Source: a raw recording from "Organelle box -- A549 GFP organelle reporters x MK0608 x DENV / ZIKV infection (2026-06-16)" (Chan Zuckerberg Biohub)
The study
Live A549 human lung adenocarcinoma cells carrying one GFP organelle marker and one mCherry virus reporter are filmed with or without dengue or Zika virus, and with MK-0608 (an inhibitor of viral genome replication) or DMSO vehicle.

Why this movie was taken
It is one of nine fields of well B6, uninfected and given 30 uM MK-0608: a drug-only control for the Zika arm, to compare with uninfected DMSO (A6), Zika with DMSO (C6) and Zika with MK-0608 (D6). Nobody chose it for what it shows; it may be uneventful. Top left: GFP-G3BP1, a stress-granule marker (maximum projection, perhaps not the cells' full depth). Top right: label-free phase, one plane. Bottom left: mCherry pAL17, a Zika translocation sensor; from general knowledge, such sensors sit in the endoplasmic reticulum and move to the nucleus when cut by the viral protease. Bottom right: merge, GFP green, mCherry magenta. Spinning-disk confocal, 0.353 µm per pixel, only 4 frames, 0, 6, 12 and 18 h after the first; cells can move, divide or detach unseen between them. Fixed contrast, gamma 0.7, bright parts can saturate; no bleaching, drift or focus correction.

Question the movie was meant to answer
Without virus but with the drug, do the distribution and brightness of G3BP1 and the sensor, or the cells' number and shape, change over 18 h?

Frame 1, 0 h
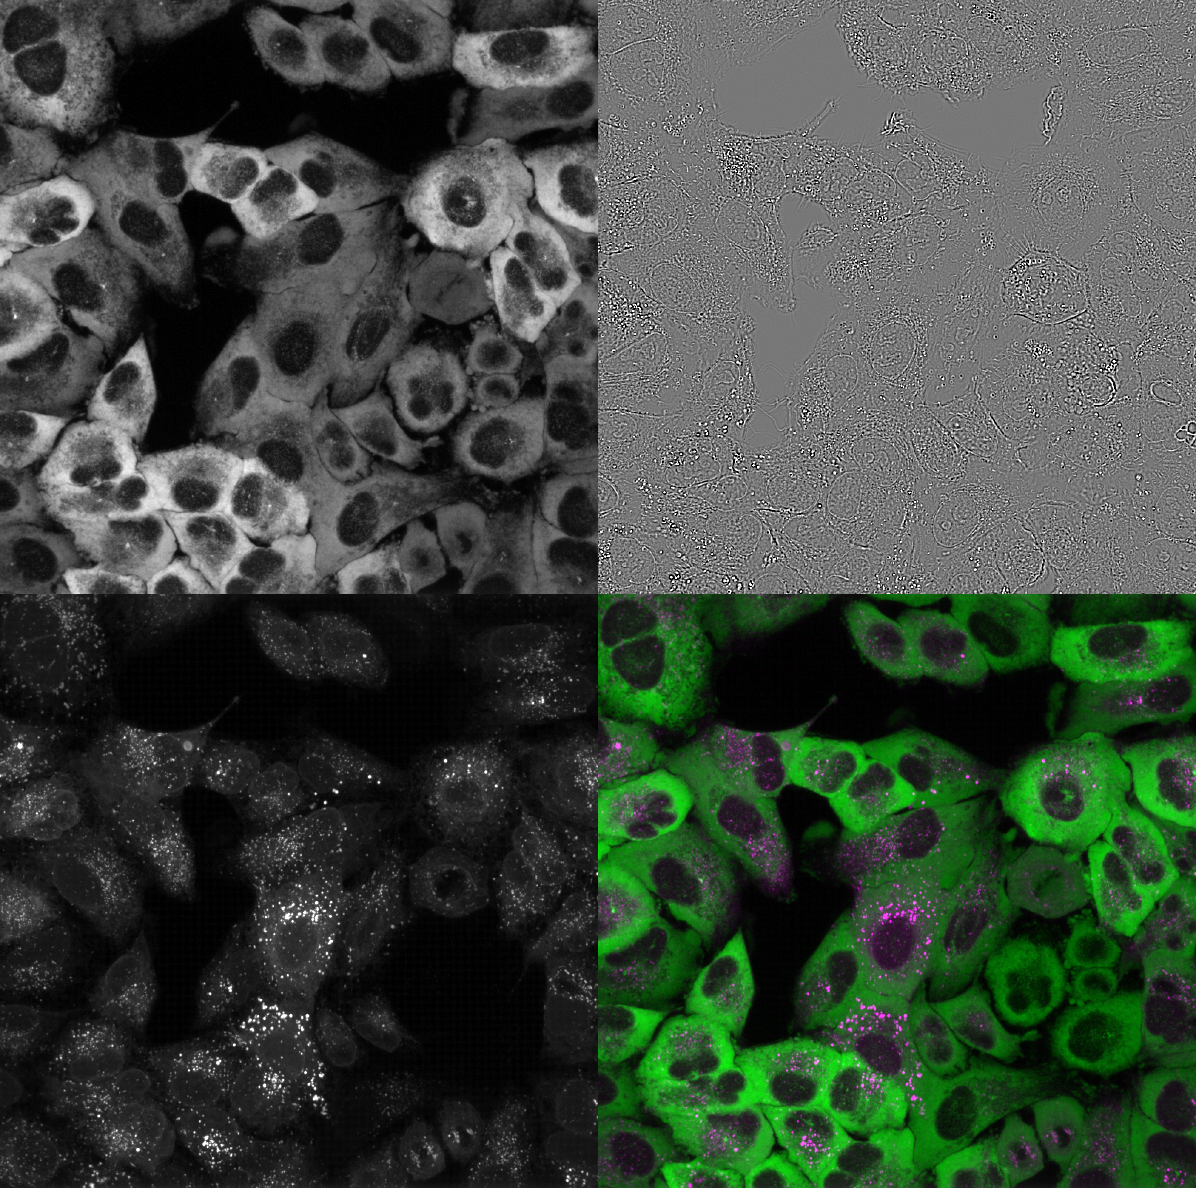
These A549 cells form a patchy epithelial sheet, each reporting on two cytoplasmic systems. G3BP1 is an RNA-binding protein that normally stays dispersed; when translation stalls and untranslated mRNA accumulates, it condenses with that RNA into stress granules. The pAL17 sensor should stay anchored at the endoplasmic reticulum unless Zika protease cuts it and releases its mCherry part to the nucleus. With no virus there is no such protease, and MK-0608, a nucleoside analogue aimed at viral RNA polymerase, has no viral target. The well therefore asks whether the drug alone stresses cells, slows growth or disturbs the reporters.

At the start most cells look unstressed: G3BP1 fills the cytoplasm smoothly and is excluded from nuclei, with only a few small specks and no convincing stress granules. Its level differs widely between neighbours, probably from uneven expression. The sensor is faint in the cytoplasm and around nuclei, plus puncta that are large and bright in two neighbouring cells; these may be lysosomes or protein aggregates. Nuclei look sensor-rich in the merge mainly because G3BP1 is absent there; the sensor alone is no brighter in nuclei than around them. One group of cells, including several rounded ones with bleb-like edges, makes G3BP1 but shows almost no sensor.

The sheet is already cycling. One rounded cell is probably in metaphase: G3BP1 fills it evenly except for a thin dark plate, and the sensor is shut out of the spindle region. A close pair with small, compact nuclei has probably just divided. Several other cells have lobed or multiple nuclei.

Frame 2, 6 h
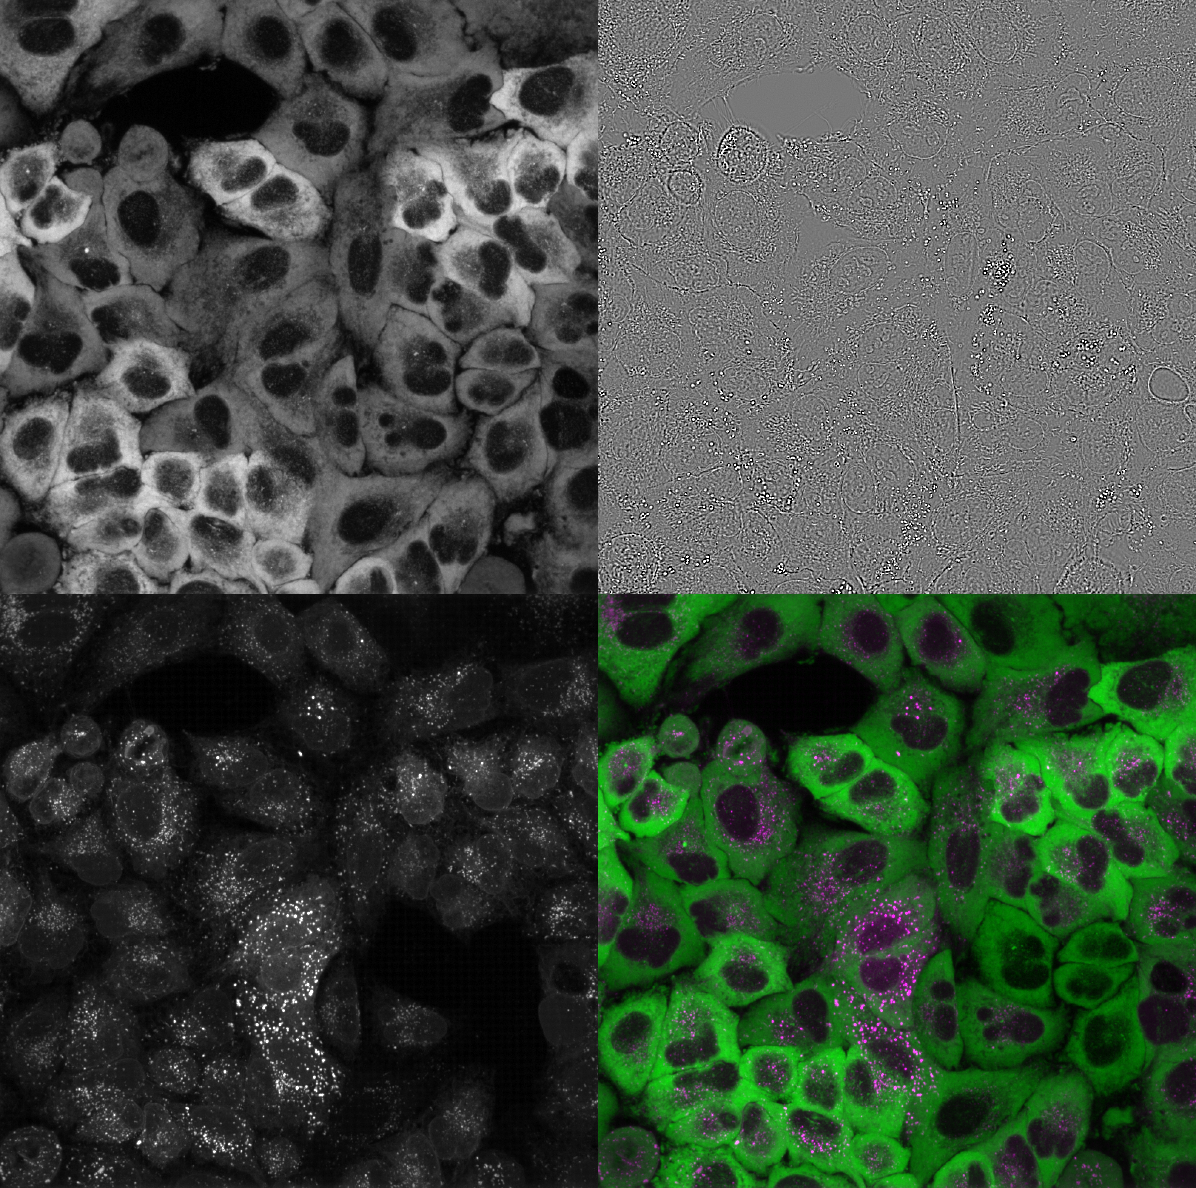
The sheet is still growing and closing its gaps, so 6 h in MK-0608 has not visibly stopped migration or division. Cells have spread or moved into most of the open substrate, which falls from about 11% to 3% of the field: the central gap is filled and the upper one is reduced to a small hole. The field is more crowded, probably from both division and inward movement.

The two small, blebby round cells seen earlier are now probably the flattened pair sharing a straight border, which suggests recently divided daughters respreading rather than dying cells. Where one of the two puncta-rich cells lay, two adjacent nuclei now sit among bright puncta. That cell probably divided and passed its puncta to both daughters, as expected of stable lysosomes or aggregates. Newly rounded cells, some with a dark, plate-like band, are probably in mitosis.

G3BP1 remains diffuse apart from rare specks, giving no sign of translational arrest. The sensor in most nuclei is only a haze about as bright as the cytoplasm around them, as at 0 h, consistent with no protease. The flattened pair and some neighbours still show almost no sensor, so both members of the pair share this trait.

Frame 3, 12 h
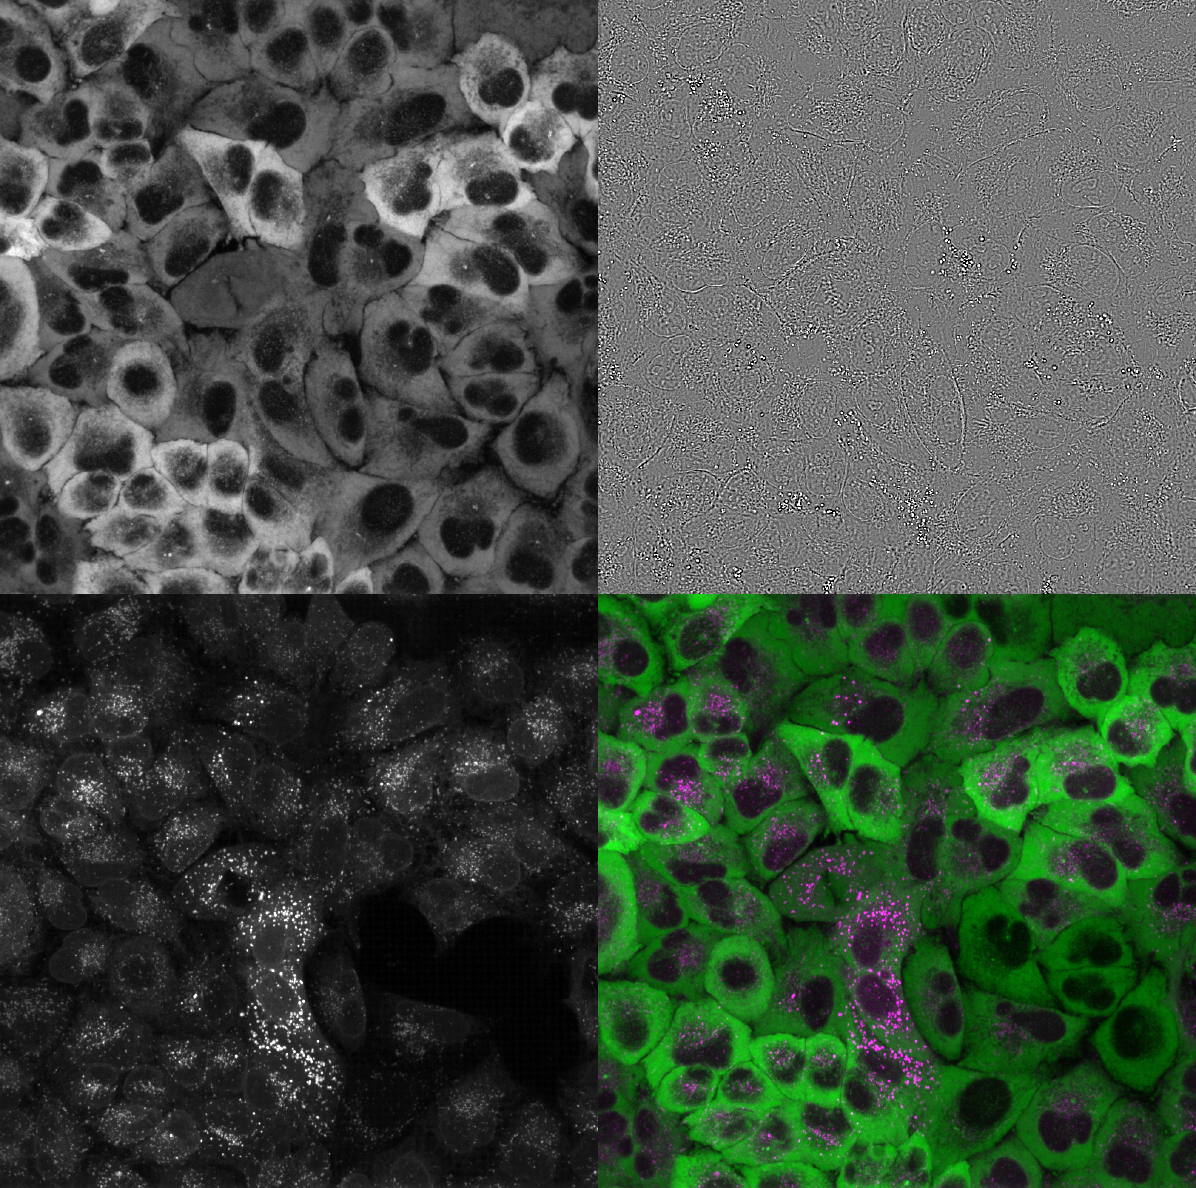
The cells have closed the last sizeable gap and are still cycling, so 12 h in MK-0608 has neither stopped their movement nor blocked mitosis. Near the closed gap, the round cells seen at 6 h have given way to small, flat cells with intact nuclei, probably daughters that finished division. Just above the puncta-rich pair, a cell that had a clear nucleus at 6 h now has G3BP1 spread through its centre around a short dark band. This is probably metaphase: the nuclear envelope has broken down, letting G3BP1 in, while condensed chromosomes exclude it.

The puncta-rich pair keeps its load as the two nuclei move apart, and the sensor-poor cells remain dim, so expression looks like a stable trait of each cell or lineage. Some nuclei carry a faint, even sensor haze, but it was already present at 6 h and does not suggest cleavage. G3BP1 shows no stress granules, and cells with lobed nuclei persist without obvious loss.

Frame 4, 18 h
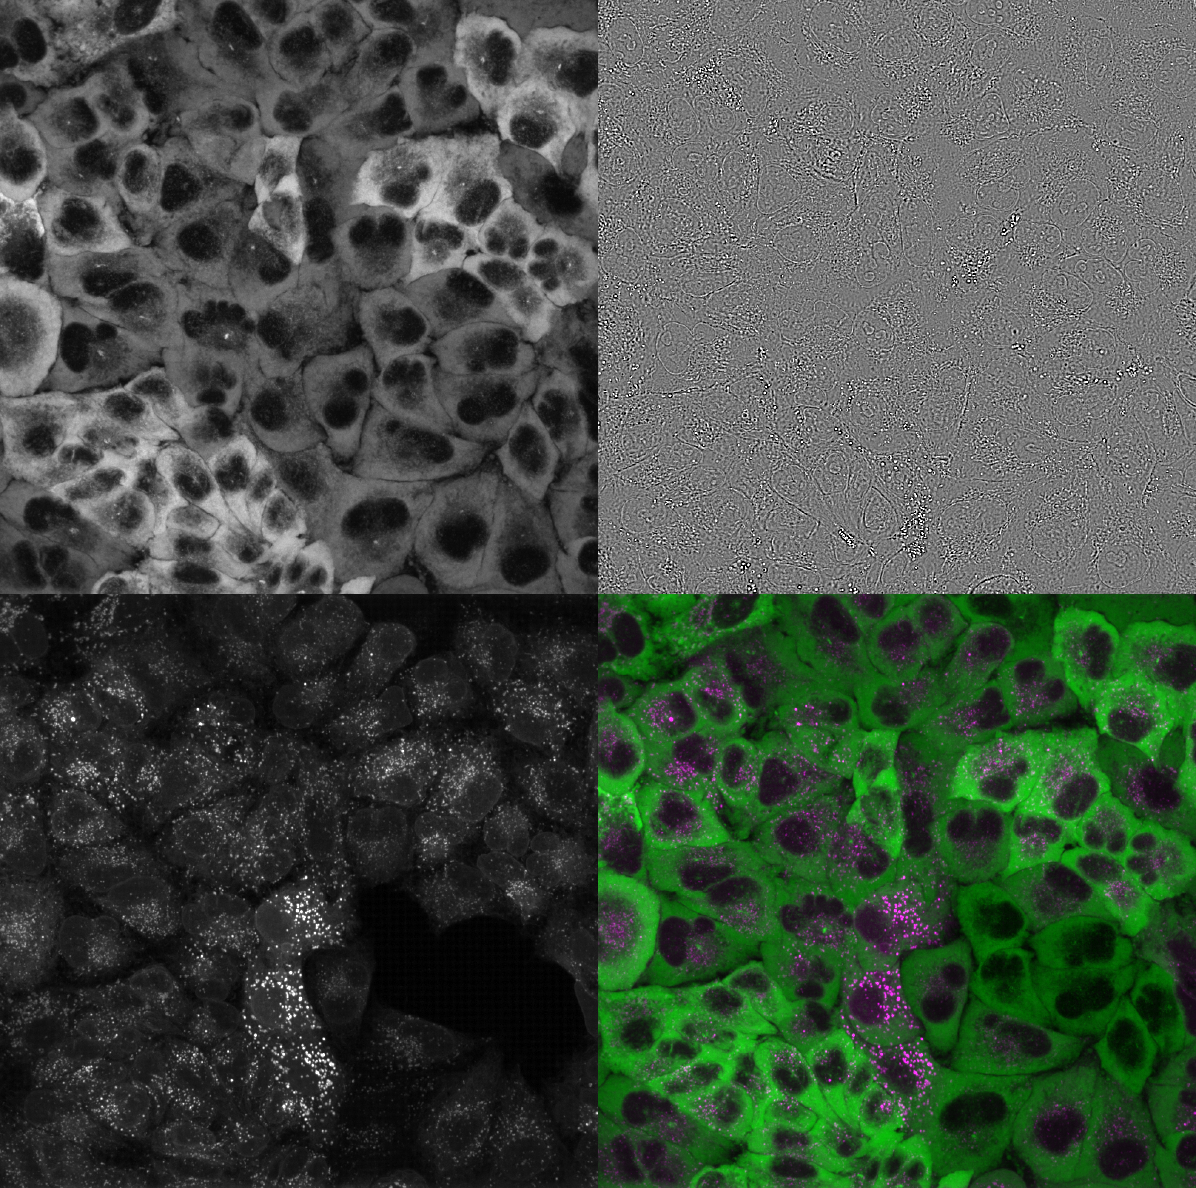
The cells keep dividing and packing into the closed sheet, now about 85 where there were about 55 at 0 h. Beside the site of the last upper hole, one cell is probably in metaphase: G3BP1 fills it evenly around a dark line, and the sensor is shut out of a zone around that line. Where the earlier metaphase cell lay, G3BP1 is again excluded from nuclei, so nuclear envelopes have reformed. One cell there has a row of small nuclear lobes, which may follow chromosome missegregation or mitotic slippage, but the unseen 6 h leaves its lineage uncertain. A second lobed cell lies close to where a non-mitotic cell with one smooth nucleus sat at 12 h, so it need not be a sister. Lobed nuclei are at least as easy to find by eye in two uninfected DMSO fields at this time, so they do not point to the drug.

The cells with high G3BP1 have become more numerous and smaller in the crowded patch, probably through division: about 17 now share an area that held about 10 at 0 h. Another such pair is squeezed between neighbours. G3BP1 stays diffuse; isolated bright specks, often one beside a nucleus, also occur in DMSO and do not resemble the many granules in individual Zika-infected cells.

The sensor shows no nuclear shift, and the puncta-rich cells and the sensor-poor group persist. Over 18 h, then, there is no clear sign of translational stress, sensor cleavage or growth arrest.

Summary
These uninfected A549 cells behave as a growing epithelial sheet whose two reporters stay largely at rest. G3BP1 condenses with untranslated mRNA when translation stalls [PMC10830107]. The pAL17 sensor should release mCherry to the nucleus only when viral protease cuts it, as a similar ER-anchored reporter does [PMC9640912]. At 0 h the sheet has open gaps and mitotic cells, G3BP1 is smooth and cytoplasmic, and the sensor is a faint haze with puncta. By 6 h cells have spread into most of the open space, and new rounded cells suggest mitosis. One puncta-rich cell has probably divided, leaving two nuclei among its puncta. By 12 h the last sizeable gap has closed, and a cell with G3BP1 around a dark central band is probably in metaphase. By 18 h the sheet is crowded with more, smaller cells, and another cell is probably in metaphase. Where the 12 h mitotic cell lay, nuclei have re-formed, one as a row of lobes. G3BP1 stays diffuse and the sensor in nuclei stays a faint haze.

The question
For this field the movie answers most of it. G3BP1 keeps its diffuse cytoplasmic pattern and level (median within about 2%), and its bright specks do not increase (68 at 0 h, 49 at 18 h). The same count rises from 99 to 381 in a Zika field with DMSO, where granules are plain. The sensor's nuclear to perinuclear ratio stays near 1 (0.98 to 0.94), against 0.96 to 2.1 in that Zika field. The diffuse sensor brightens by about a quarter over 18 h. Two uninfected DMSO fields gain about 30%, so crowding or continued expression is a likelier cause than the drug. Cells close the gaps by 12 h and rise from about 55 to 85 by eye, becoming smaller, as expected of growth; DMSO fields also fill in. The drug therefore does not arrest this field. Whether it slows growth modestly is open, because the DMSO fields compared started sparser and fields of one well are not independent. Brief stress granules between frames could be missed, and bleaching and focus were not corrected.

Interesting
First, cells with lobed or clustered nuclei are present at 0 h and look more frequent at 18 h, but a rough outline measure shows no rise. They are at least as easy to find in DMSO at 18 h, so they are probably a trait of these A549 cells or of crowded culture rather than a drug effect. I am confident of the shapes, not the cause. Score them blind in A6 and B6 and follow a histone marker every few minutes.

Second, a group of cells with almost no sensor, close to empty substrate in brightness, stays together for 18 h while still expressing G3BP1. It probably includes a pair of sisters that both lack it. It is probably a clone that lost or silenced the sensor, and would report infection falsely as negative. I am fairly confident it is stable, less so of the mechanism. Test by sorting these cells and measuring sensor DNA and mRNA.

Third, the large sensor puncta persist through a probable division. They may be lysosomes, since mCherry resists acid quenching [PMC3931630], or ER-derived aggregates. Smaller puncta occur in DMSO and infected cells too, so neither drug nor cleavage is needed to make them. Their identity is a guess. LysoTracker, an ER marker and an anti-sensor antibody would distinguish these.

